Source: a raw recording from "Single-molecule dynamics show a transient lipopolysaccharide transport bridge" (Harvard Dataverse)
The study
The authors film single dye-labelled subunits of the lipopolysaccharide (LPS) transport machine (LptA, B, C, D or E), which carries LPS from the inner to the outer membrane, in bacteria (inferred to be live Escherichia coli). Conditions include induction of LptC variants and LpxC inhibition, with controls.

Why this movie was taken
It is one of several recordings of labelled LptA, a periplasmic subunit, in cells carrying arabinose-inducible extra wild-type LptC, here induced (concentration unknown); uninduced controls exist. Yellow to white is LptA (tag and dye unknown). Blue is cell bodies from one inverted phase-contrast still taken about 21 s earlier and repeated in every frame, so it cannot show change and may be offset. TIRF lights only the cell side next to the coverslip. 150 frames, 0.10 s apart, 0 to 15.2 s, the start of a 51 s recording; no stimulus recorded during it. Spot-rich 30.7 µm crop, 0.080 µm per pixel, lightly smoothed, static background subtracted, fixed contrast (brightest objects saturate), no bleach or drift correction. Spots may vanish by bleaching, blinking or leaving the lit zone; some may be dye on the glass. Brightness and spot counts are not comparable between movies.

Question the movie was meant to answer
How do labelled LptA spots behave, in position and movement, when extra LptC is induced?

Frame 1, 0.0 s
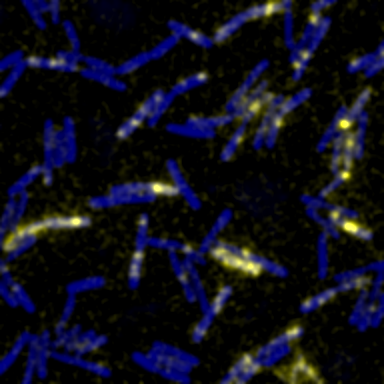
LptA is the periplasmic link in the machine that carries LPS to the surface of these rod-shaped bacteria, inferred to be *E. coli*. In other work, the ATP-driven LptB2FG complex extracts LPS from the inner membrane and passes it through LptC to LptA, whose stacked β-jellyroll domains form a bridge to LptD/LptE in the outer membrane. An LptA held in a complete bridge, tethered at both membranes, should move little, LptA docked only at the inner membrane should creep with it, and unbound LptA should diffuse through the periplasm fast enough to blur within a 0.1 s frame. Extra LptC might add docking sites, although LptC recruits LptA only when the inner-membrane complex is correctly formed (PMC8727689). It could therefore stabilise LptA, capture it in partial complexes that drift with LptC, or change little; the recording can test how LptA moves under that condition.

At the start, labelled LptA is spread very unevenly among cells. Many rods carry little signal, several have one or a few discrete spots along the body or near a pole, and a few, including a long curved cell, are lit along much of their length, consistent with crowded or mobile molecules. The few saturated foci may hold one LptA or several, because the display limit hides their true brightness. Signal outside any cell outline, as at the lower edge, may be dye on the glass. One frame cannot separate bridged from diffusing LptA; that requires following the spots.

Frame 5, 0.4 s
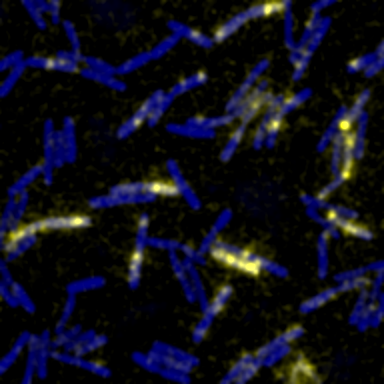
LptA is already showing two behaviours: some molecules stay put while others redistribute between frames. The two saturated foci in the cluster of near-parallel rods, and a dimmer one between them, hold their positions for 0.4 s. A free periplasmic protein would probably wander about a micrometre in that time, so they are held by something, whether LPS bridges, LptC or an aggregate. The display saturates at the two brightest, so their brightness cannot say how many LptA molecules each contains. In the long curved cell and other strongly lit rods, LptA fills the body with a graininess that changes from frame to frame, as expected for crowded, mobile or overlapping molecules.

Some foci are short-lived. In the bright rod below that cluster, the stronger focus persists to 0.3 s, then falls within one frame to an elongated streak, while its neighbour remains compact. A focus in the paired rods above fades after 0.2 s. Release into the mobile pool could explain either loss, but bleaching, blinking or leaving the lit zone would look the same.

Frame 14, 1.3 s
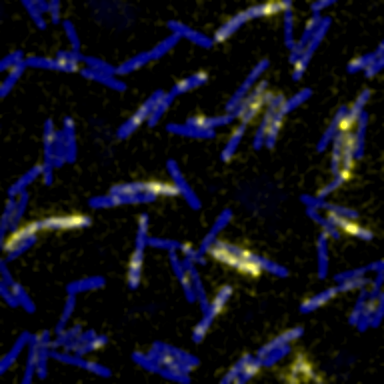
LptA keeps its split between held and exchanging molecules. The two saturated foci in the cluster of near-parallel rods have stayed in place throughout, more than a second in all, while the fainter LptA around and between them shifts and is weaker by 1.3 s. That strengthens the case for anchoring or aggregation, but cannot say whether both membranes are involved.

In the bright rod below, the lost focus was not simply bleached away, because a strong focus is back in the streaked half by 0.6 s. It weakens to a streak at 1.2 s and is compact again at 1.3 s at nearly the same place, while the neighbouring focus fades. A held LptA under a flickering mobile pool would give this, though blinking or movement through the lit zone could do the same. In the V-shaped pair, the spot near the shared pole brightens and dims severalfold but has not moved since the start, so its LptA is held and only its signal fluctuates. A second spot about a micrometre from it fades after 0.6 s, as a briefer capture or a bleached dye would.

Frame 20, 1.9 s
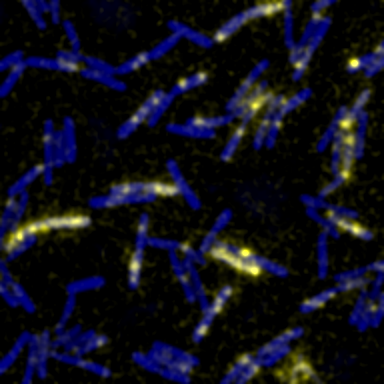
LptA can become more concentrated at a site within a few tenths of a second. At one pole of the rod at the upper right edge, a weak spot that has been in place since the start brightens from 1.6 s, saturates by 1.8 s and is still in place at 1.9 s. Bleaching cannot make a gain, so LptA molecules were probably captured at a site that already held some, or a bright cluster moved deeper into the lit zone; recovery from blinking could also contribute.

In the cluster of near-parallel rods, the dimmer middle focus between the two brightest ones has been there from the start and sharpens at about 1.5 to 1.7 s without changing position, consistent with a third group of held LptA. The two older foci have not moved, but both are dimmer at 1.9 s, so their position is more stable than their signal, through bleaching, blinking or LptA exchange. In the bright rod below, the focus has spread back into a streak. None of this shows whether the holding partner is LptC, a complete bridge or an aggregate.

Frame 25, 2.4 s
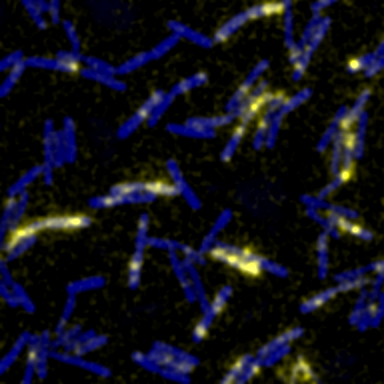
Held sites keep their positions while the amount of LptA signal at each changes. In the cluster of near-parallel rods, the lower long-lived focus brightens at 2.2 s and stays saturated to 2.4 s, so its earlier dimming was not simply irreversible bleaching. Meanwhile the upper focus fades to a weak patch by 2.4 s, and the middle one sharpens at 2.1 s, then loosens without leaving. LptA molecules probably arrive and leave at anchored sites, though blinking or small shifts in depth could produce the same change.

In the bright rod below, the focus is compact at 2.0 s, a streak from 2.1 to 2.3 s, and compact again at 2.4 s near the same place, favouring a recurring capture site within a mobile pool. The newly lit pole at the upper right edge has now stayed saturated in place for about 0.6 s, more consistent with anchoring or aggregation than free diffusion. Whether extra LptC creates these sites still needs the uninduced comparison.

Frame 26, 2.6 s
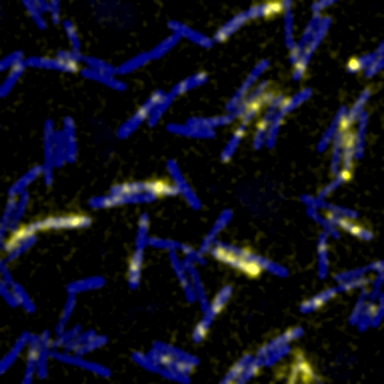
LptA keeps being held at the same few sites while the signal between them rearranges. In the cluster of near-parallel rods, the upper focus, a weak patch at 2.4 s, is compact again close to its old position. Its fade was therefore not simply permanent bleaching, and a persistent docking site that regains LptA is a reasonable guess, with blinking or a small depth change as alternatives. The middle focus has meanwhile loosened into a diffuse patch, while the lower one stays saturated and in place.

The bright rod below keeps its compact focus, and the newly lit pole has now been held for about 0.8 s. In the touching pair near the centre-left, a broad streak of LptA has condensed into a saturated focus in one rod, close to where a compact focus sat from 0 to about 1.5 s. Return to the same place favours a held LptA, or a preferred site, over chance crowding of mobile molecules, but does not show that LptC is the partner.

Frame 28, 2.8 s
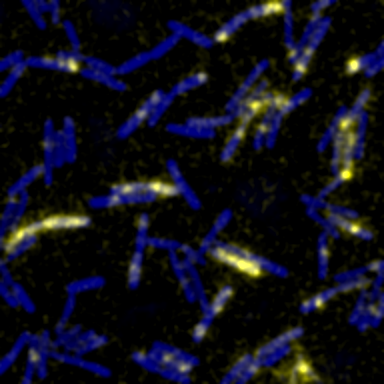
LptA at several sites loosens and tightens about a fixed position, while at least one molecule is clearly travelling. In the short rod below the bright one, a single LptA spot appeared near the upper end at 2.2 s and has since crept about 0.4 µm along the cell. That is far slower than a free periplasmic protein and too far for a fixed bridge, so this LptA is probably carried by something in a membrane, perhaps LptC.

In the touching pair near the centre-left, the focus that condensed at 2.6 s is drawn out at 2.7 s and compact again at 2.8 s at almost the same place. In the brightly lit pair near the centre, a focus that was still compact at 2.7 s has merged into a continuous streak at 2.8 s, as mobile LptA would if it redistributed along the envelope.

In the cluster of near-parallel rods, the lower focus stays saturated in place and the upper one persists, slightly looser. The bright rod below goes from focus to streak and back to nearly the same spot within 0.2 s, strengthening the idea of a recurring site, though blinking over a dense pool could mimic it. The newly lit pole has kept its signal for about a second, so its LptA is still confined there.

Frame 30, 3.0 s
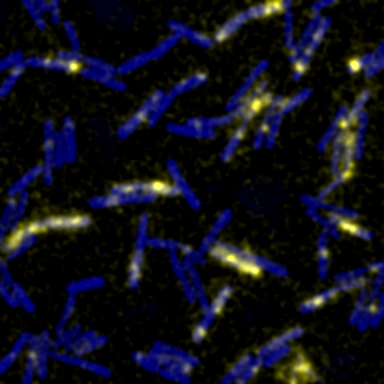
LptA is now letting go, at least briefly, at a site that had looked firmly held. In the cluster of near-parallel rods, the lower long-lived focus is still compact and saturated at 2.9 s, then loosens within one frame to a weaker, elongated patch near the same place. Some LptA molecules may have detached or moved within a confined zone, though partial bleaching, blinking or a depth change would look similar. The upper focus dips at 2.9 s and is compact again at 3.0 s, so its position again outlasts its signal.

In the touching pair near the centre-left, the saturated focus stays through 2.9 and 3.0 s without moving, as held LptA would. In the bright rod below the cluster, a second focus appears at 3.0 s about 0.6 µm from the first, so that rod now seems to hold LptA at two places. Among the crossing rods near the top centre, one LptA focus strengthens in place as signal in a neighbouring rod fades; these are probably independent. The newly lit pole stays held and is compact again, so its broadening was only transient.

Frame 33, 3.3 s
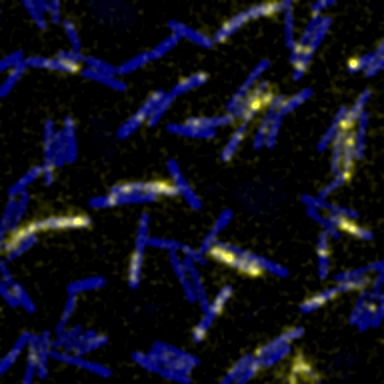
LptA is resettling at its long-held sites while shorter-lived concentrations elsewhere shift. In the cluster of near-parallel rods, the lower focus, loose at 3.0 s, is compact again by 3.1 s and stays so through 3.3 s, though less bright than at its peak. Any letting go was therefore brief or partial. The upper focus stays put, and the middle one, diffuse since about 2.4 s, sharpens again in its old place at 3.3 s. Anchored LptA probably marks all three sites while mobile LptA passes over them, but blinking could contribute.

In the bright rod below, two foci about 0.7 µm apart are both present at 3.3 s. In the touching pair near the centre-left, the focus holds to 3.2 s, then its peak lies about half a micrometre nearer the pole; the LptA may have moved along the rod, or a neighbouring molecule may now outshine it. A focus in the chain of rods at the upper left, held since about 2.0 s, dims by 3.3 s. The focus near the end of the long curved cell, present from the start, brightens. The upper-right pole has now been saturated for about 1.5 s, favouring stable confinement there, with an aggregate still possible.

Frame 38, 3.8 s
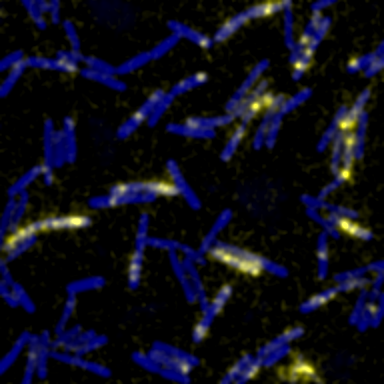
LptA is held at more than one site in several cells, while a molecule in a sparsely labelled cell keeps travelling. In the short rod below the bright one, the single LptA spot dims after 3.6 s but does not disappear, and by 3.8 s lies more than half a micrometre from where it appeared at 2.2 s. Slow, stepwise creep of this kind suggests LptA riding on a membrane partner rather than locked in a bridge.

In the cluster of near-parallel rods, the middle focus flickers but stays in place from 3.3 to 3.8 s, as a third held site should. The lower focus stays compact; the upper one is joined by a second spot about a cell width away, clearest at 3.5 to 3.6 s and possibly in a neighbouring rod.

At the upper-right pole, LptA dims from 3.6 s and is weak by 3.8 s without moving, after about two seconds at full strength. Molecules leaving a confined cluster or stepwise bleaching would both fit.

Two sparsely labelled sites, one pole beside the long upper rod and one in the packed group at the bottom, gain foci at about 3.6 s that last to 3.8 s. These look like brief captures, but none identifies LptC as the partner.

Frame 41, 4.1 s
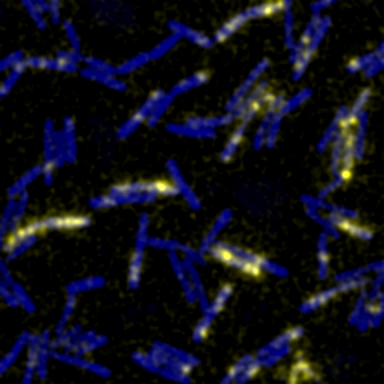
LptA is showing a range of mobilities, with one site holding firm, others gaining or losing signal, and one molecule moving steadily. In the short rod below the bright one, the LptA spot has now covered about 0.9 µm along the cell in the two seconds since it appeared, roughly what a slowly diffusing membrane protein would do. This is the clearest sign so far that some visible LptA is neither bridged in place nor free, and docking on inner-membrane LptC is one plausible explanation.

In the cluster of near-parallel rods, the lower focus stays compact and saturated throughout, but the middle one loosens at 4.0 s and is drawn out along the rod by 4.1 s. The upper signal resolves into two neighbouring spots, so it probably comes from at least two groups of LptA.

Mobile LptA also condenses in the bright central pair, where a focus saturates by 4.0 s, while the long curved cell's end focus loosens at 4.1 s without shifting its peak. The pole beside the long upper rod loses its focus by 3.9 s, but the bottom-group focus lasts about half a second. Brief binding and blinking remain difficult to separate.

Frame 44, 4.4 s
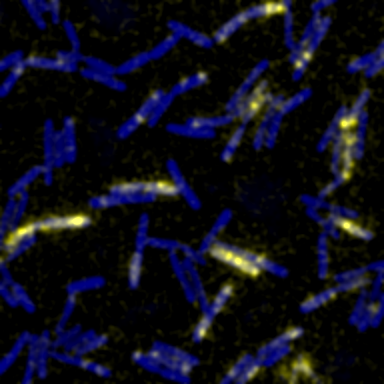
At the long-held sites, LptA keeps its position while the amount of signal changes. In the cluster of near-parallel rods, the lower focus drops sharply between 4.1 and 4.2 s, then stays weaker but in place to 4.4 s. A step this abrupt fits loss of some dyes or molecules from a multi-LptA site, or a dye switching to a dimmer state, better than the whole site moving away. The paired upper spots stay put and strengthen, while the middle site regains a sharp focus at 4.3 s, then loosens again.

The upper-right pole flickers as it fades: its LptA signal recovers partly at 4.2 s, without saturating, falls at 4.3 s and is at background by 4.4 s, all at one position. Bleaching, blinking or release could explain this, but travel along the cell could not. The short rod's travelling spot is last seen at 4.3 s, so its disappearance also has several possible causes. In the touching pair at centre-left, the focus weakens after 4.2 s, whereas the long curved cell's end focus tightens, consistent with a mobile pool around held molecules. None of this identifies LptC as the partner.

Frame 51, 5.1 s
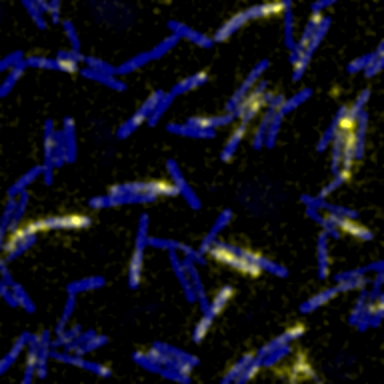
LptA is still being held at the established sites, while a brief concentration comes and goes elsewhere. In the chain of rods at the upper left, diffuse LptA gathers from about 4.6 s and is a compact bright focus only at 4.9 to 5.0 s, spreading and shifting about half a micrometre by 5.1 s. The same rod had held a focus nearby from about 2.0 to 3.8 s, so this is at most a short return. A flash of about 0.2 s could be brief capture, crowding of mobile LptA or blinking.

In the cluster of near-parallel rods, the paired upper spots merge into one dominant saturated focus at 5.1 s. The lower focus, after its earlier drop, stays dimmer but does not move, as expected if fewer active dyes remain on an anchored group.

In the bright rod below, LptA alternates between two places about 0.7 µm apart. The focus at one of them leads from about 4.0 to 4.9 s, and at 5.0 s the other, where the peak had been for the first four seconds, takes over before a streak replaces it. Two held sites in one rod explain this more simply than a single recurring one, though crowding remains possible. The upper-right pole stays dark.

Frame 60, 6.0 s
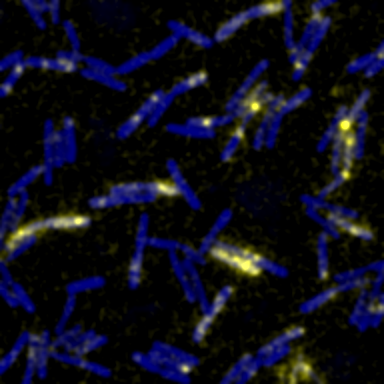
LptA stays anchored at the long-held sites, and its signal tightens there. In the cluster of near-parallel rods, the upper focus, elongated at 5.1 to 5.3 s, is a single compact spot by 5.7 s, probably because its second group went dark or left. The lower focus dips at 5.4 s, saturates at 5.5 s and stays put, so its earlier drop did not mean a steady loss of active dyes. The middle focus loosens, then re-forms from 5.7 s.

In the bright rod below, LptA peaks at 5.3 s and again from 5.7 to 5.9 s at the place it occupied for the first four seconds, with streaks between, supporting a persistent site there. In the bright central pair, mobile LptA condenses at 5.7 s and remains concentrated to 6.0 s, consistent with capture or crowding.

At 5.4 s a bright spot appears just outside any cell outline and is nearly gone by 5.5 s. It is probably dye or protein touching the glass, so one-frame flashes alone cannot establish LptA binding.

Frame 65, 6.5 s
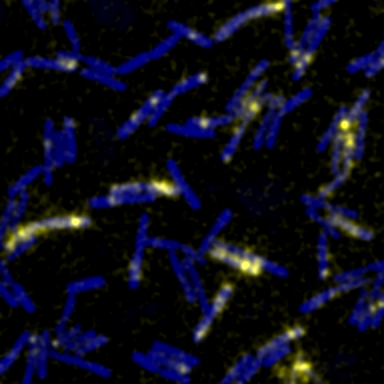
LptA disappears from one of the long-held sites in a single step while its neighbours stay anchored. In the cluster of near-parallel rods, the lower focus, still compact at 6.0 s, is gone by 6.1 s and has not returned by 6.5 s, unlike its earlier dips. No focus visibly slides away along the rod. A one-step loss fits the last one or few active dyes bleaching or entering a long dark state, or LptA being released and blurring into the periplasmic pool. The upper focus keeps its place and brightness, so a general shift in focus is unlikely, while the middle one again loosens and sharpens in place.

Among the crossing rods near the top centre, LptA dims from 6.2 s without its peak moving. In the bright central pair, the focus that condensed at 5.7 s persists, so LptA there has been held for about 0.8 s, longer than a chance overlap would be expected to last. The bright rod below returns to a streak by 6.3 s.

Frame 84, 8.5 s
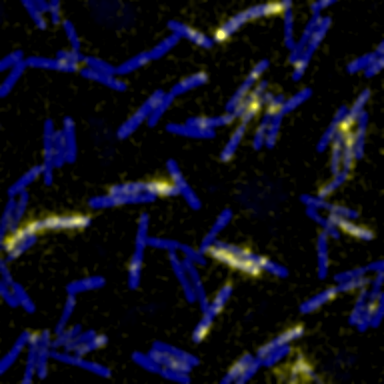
LptA is travelling slowly in several cells, beside sites that do not move. In the packed group at the bottom, a focus that had stayed put until about 6.5 s creeps about 0.9 µm by 8.2 s. In the short rod, a spot resting near one end leaves it after 7.5 s and moves about 0.7 µm back along the cell before vanishing at about 8.5 s. Among the crossing rods, a spot that had wandered over about a micrometre since the start disappears at 7.0 s. These tracks correspond to roughly 0.05 to 0.1 µm²/s, slower than a simple inner-membrane protein (0.43 µm²/s, PMC4276291), as might be expected for LptA docked on a membrane complex without a fixed bridge.

At one pole of the long upper curved rod, LptA gathers in the same slow way. A weak spot lies about half a micrometre inside the pole at 7.1 s, two spots are resolved at 7.8 to 7.9 s, and a saturated focus sits at the pole from 8.3 to 8.5 s, so arrival and possible merging fit better than a gain at a fixed site.

In the bright central pair, the focus that formed at 5.7 s holds its place until 7.9 s, then spreads into a streak by 8.2 s. In the near-parallel cluster, the lower focus has still not returned, so bleaching or lasting LptA release now fits better than brief blinking. The upper focus stays anchored while the middle one fluctuates in place.

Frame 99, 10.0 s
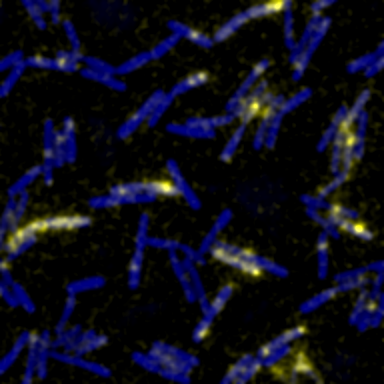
LptA slides back from a polar site and is lost, while other molecules settle at new sites. The focus at one pole of the long upper curved rod has weakened by 8.8 s, is split along the cell at 9.0 s, re-forms about half a micrometre from the pole by 9.5 s and is gone by 10.0 s. Both approach and retreat were slow, so this looks like LptA drifting with a membrane partner rather than docking firmly, with release, bleaching or blinking ending it. The opposite pole stays bright. The focus near the end of the long curved cell, in place since the start, fades between 8.5 and 8.8 s.

In the bright rod below the near-parallel cluster, LptA gathers into a focus by 9.5 s that is still in place at 10.0 s. A focus in the rod beside it has lasted since about 8.7 s, and the short rod beneath regains a spot by 9.5 s. These gains fit capture of mobile LptA, or dye recovery.

In the cluster itself, the upper focus dims by 10.0 s as the middle one strengthens, with no visible transfer. LptA in the touching pair at centre-left stays concentrated near one end for about a second.

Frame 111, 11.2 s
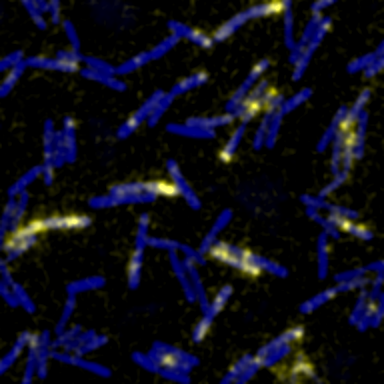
LptA is lost in a single step at one of the longest-held sites. In the V-shaped pair, the spot near the shared pole has stayed within about 30 nm of one position since the start, then falls from full strength at 10.7 s to background by 10.9 s. Nothing is seen sliding away, so the last active dye bleached or went dark, or LptA was released and blurred into the periplasm.

In the bright rod below the near-parallel cluster, LptA occupies two places about a micrometre apart. The focus in place since 9.5 s is joined at 10.8 s by a stronger one where a weaker peak had already been present, and the two coexist to 11.2 s, the first briefly brighter at 11.1 s. Because both are present together, this is not one molecule changing site; separate capture or dye recovery fits. The neighbouring focus is compact at 10.2 s, then disperses.

Among the crossing rods near the top centre, LptA builds up at one rod's pole from about 10.8 s and is bright by 11.2 s, a gain bleaching cannot explain, while the main focus nearby stays anchored. In the near-parallel cluster, the upper focus regains strength by 10.2 s. LptA in the touching pair at centre-left remains confined near one end, now for over two seconds.

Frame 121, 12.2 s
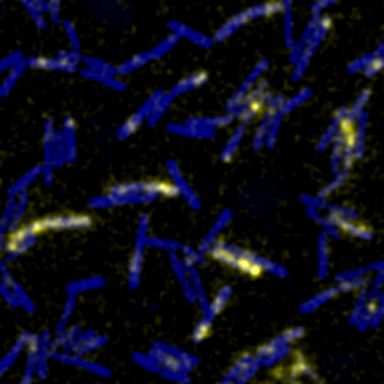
LptA is redistributing on both sides of its balance: some holds end while new ones form within the same second. In the bright rod below the near-parallel cluster, the focus that appeared at 10.8 s stays put until about 11.7 s, then gives way to a streak weighted toward the nearer pole. This roughly one-second dwell fits release into the mobile pool, though bleaching or blinking of some dyes could contribute. The short rod's spot also fades after 11.5 s.

The polar build-up among the crossing rods was brief: it weakens by 11.4 s and only a remnant is left at 12.2 s, while the main focus nearby keeps its place.

In the bright central pair, mobile LptA condenses into one focus by 12.0 s, and a focus beside it at the cell end, dim before, saturates by 12.2 s, through capture or crowding. LptA also appears at the upper-right edge from about 11.8 s, some 2 µm from the pole that went dark at 4.4 s, so this is a separate site and not recapture at the old one. In the near-parallel cluster, the upper and middle sites still hold.

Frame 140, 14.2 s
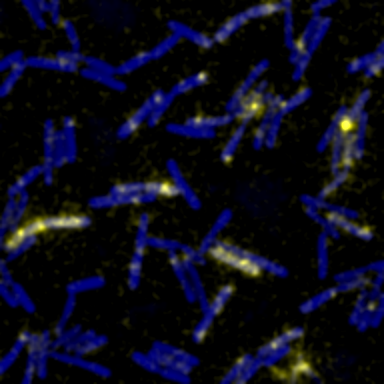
LptA is lost in one step from another long-held site. In the near-parallel cluster, the middle focus, in place since the start, is compact and bright at 13.3 s and gone in the next frame, and it is still absent at 14.2 s. Loss within one frame without sideways movement fits bleaching of the last active dye, or release of LptA into the fast pool. The upper signal strengthens over the same period and tightens into a single saturated spot by 14.2 s, but much of its rise came at 12.4 to 13.1 s, before the middle was lost. Transfer between the two is therefore not needed, and no spot is seen crossing.

In the bright central pair, the focus at the cell end stays in one place to 13.9 s and dims into a streak by 14.2 s. A peak has been detectable at that end in nearly every frame since the start, so this is a lasting accumulation whose brightness fluctuates rather than a separate two-second dwell. The short rod below the cluster regains an LptA spot from 12.5 to 13.5 s with little movement, then loses it. LptA stays concentrated near one end of the touching pair at centre-left, with LptC's role still unresolved.

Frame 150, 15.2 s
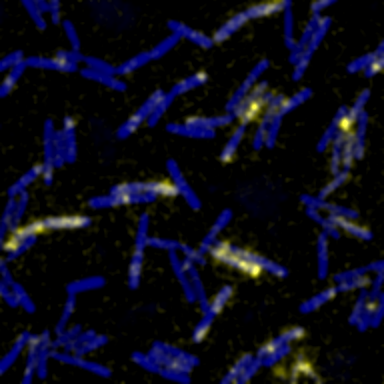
LptA regathers quickly at one end of the bright central pair, where it had just spread into a streak. Two neighbouring foci form there by 14.4 s and look fused at 14.5 to 14.7 s. The one nearer the pole is still held at 15.2 s, while the inner one weakens. The polar one returns to exactly its earlier place, so a persistent site or polar pocket fed by a mobile pool is likely, with crowding, projection at the cell end or dye recovery as alternatives.

In the near-parallel cluster, the upper focus stays fixed through the interval and is smaller by 15.2 s, but the middle site does not return, so its loss now looks lasting. A spot in the V-shaped pair at the upper right fades after 14.4 s, whereas LptA regains a focus near the upper-right edge from 14.9 s, at the site it occupied around 12 s. The main focus among the crossing rods has not moved measurably since the start.

Over 15 s, LptA has shown three behaviours: foci fixed for seconds or the whole recording, spots creeping along the cell, and a fast, blurred pool. Attributing any of them to extra LptC needs the uninduced cells.

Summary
LptA carries LPS across the periplasm. In other work, its stacked β-jellyroll domains link LptC at the inner membrane to LptD/E in the outer membrane. A bridged LptA should barely move, LptA docked only at the inner membrane should creep, and free LptA should blur within one frame.

Over 15.2 s, LptA showed all three kinds of motion. Some foci stayed fixed: the main one among the crossing rods kept its position to about 25 nm from 0 to 15.2 s, and the upper focus of the near-parallel cluster persisted despite fading and splitting. Other fixed foci ended abruptly, the lower cluster focus by 6.1 s, one in the V-shaped pair by 10.9 s and the middle cluster focus by 13.4 s. Other spots crept along their cells: about 0.9 µm in the short rod (2.2 to 4.3 s), about 0.9 µm in the bottom group (6.5 to 8.2 s), and toward then away from a pole of the long upper curved rod (7.1 to 9.5 s). A few strongly labelled cells were filled by shifting streaks. Bleaching, blinking and depth changes also alter the signal.

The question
The movie answers this partly. With extra LptC induced, LptA spots range from fixed (crossing-rod focus, 0 to 15.2 s) through slowly mobile, roughly 0.05 to 0.1 µm²/s (short rod, 2.2 to 4.3 s), to a pool too fast or dense to follow (long curved cell). Most travel is undirected. Among well-separated spots tracked the same way, near-stationary ones filled about 37 to 46% of tracked time here and 28 to 68% across four induced recordings, against 76 to 97% in two uninduced ones, depending on detection threshold. This suggests that extra LptC goes with more slowly moving LptA, as if LptA were captured in partial inner-membrane complexes. It is not proof: the uninduced recordings gave only about 30 to 50 usable tracks each, the induced ones show many more spots, label load may differ, and arabinose itself was not controlled for. No spot is shown to be a complete bridge.

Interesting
1. Some LptA moves slowly along the envelope, as in the short rod at 2.2 to 4.3 s and the bottom group at 6.5 to 8.2 s. I am confident of the motion, less so that LptC carries it; an outer-membrane partner is also possible. Two-colour tracking of LptA with LptC or LptB, and an LptC variant that cannot bind LptA, would test it.

2. Fixed sites lose LptA independently and in about one frame: the lower cluster focus by 6.1 s, the V-shaped pair at 10.8 s and the middle cluster focus by 13.4 s. I am confident of the timing but not the cause, which may be bleaching of one or a few dyes or bridge disassembly. Varying laser exposure, counting bleaching steps and co-imaging LptD would separate these.

3. Neighbouring rods differ greatly in LptA signal from 0.0 to 15.2 s, the long curved cell staying bright along its length. The difference is clear in TIRF, but could reflect LptA amount, envelope damage, uneven labelling or contact with the glass. Whole-cell imaging with a viability dye, a second label and an LptC reporter could distinguish them.

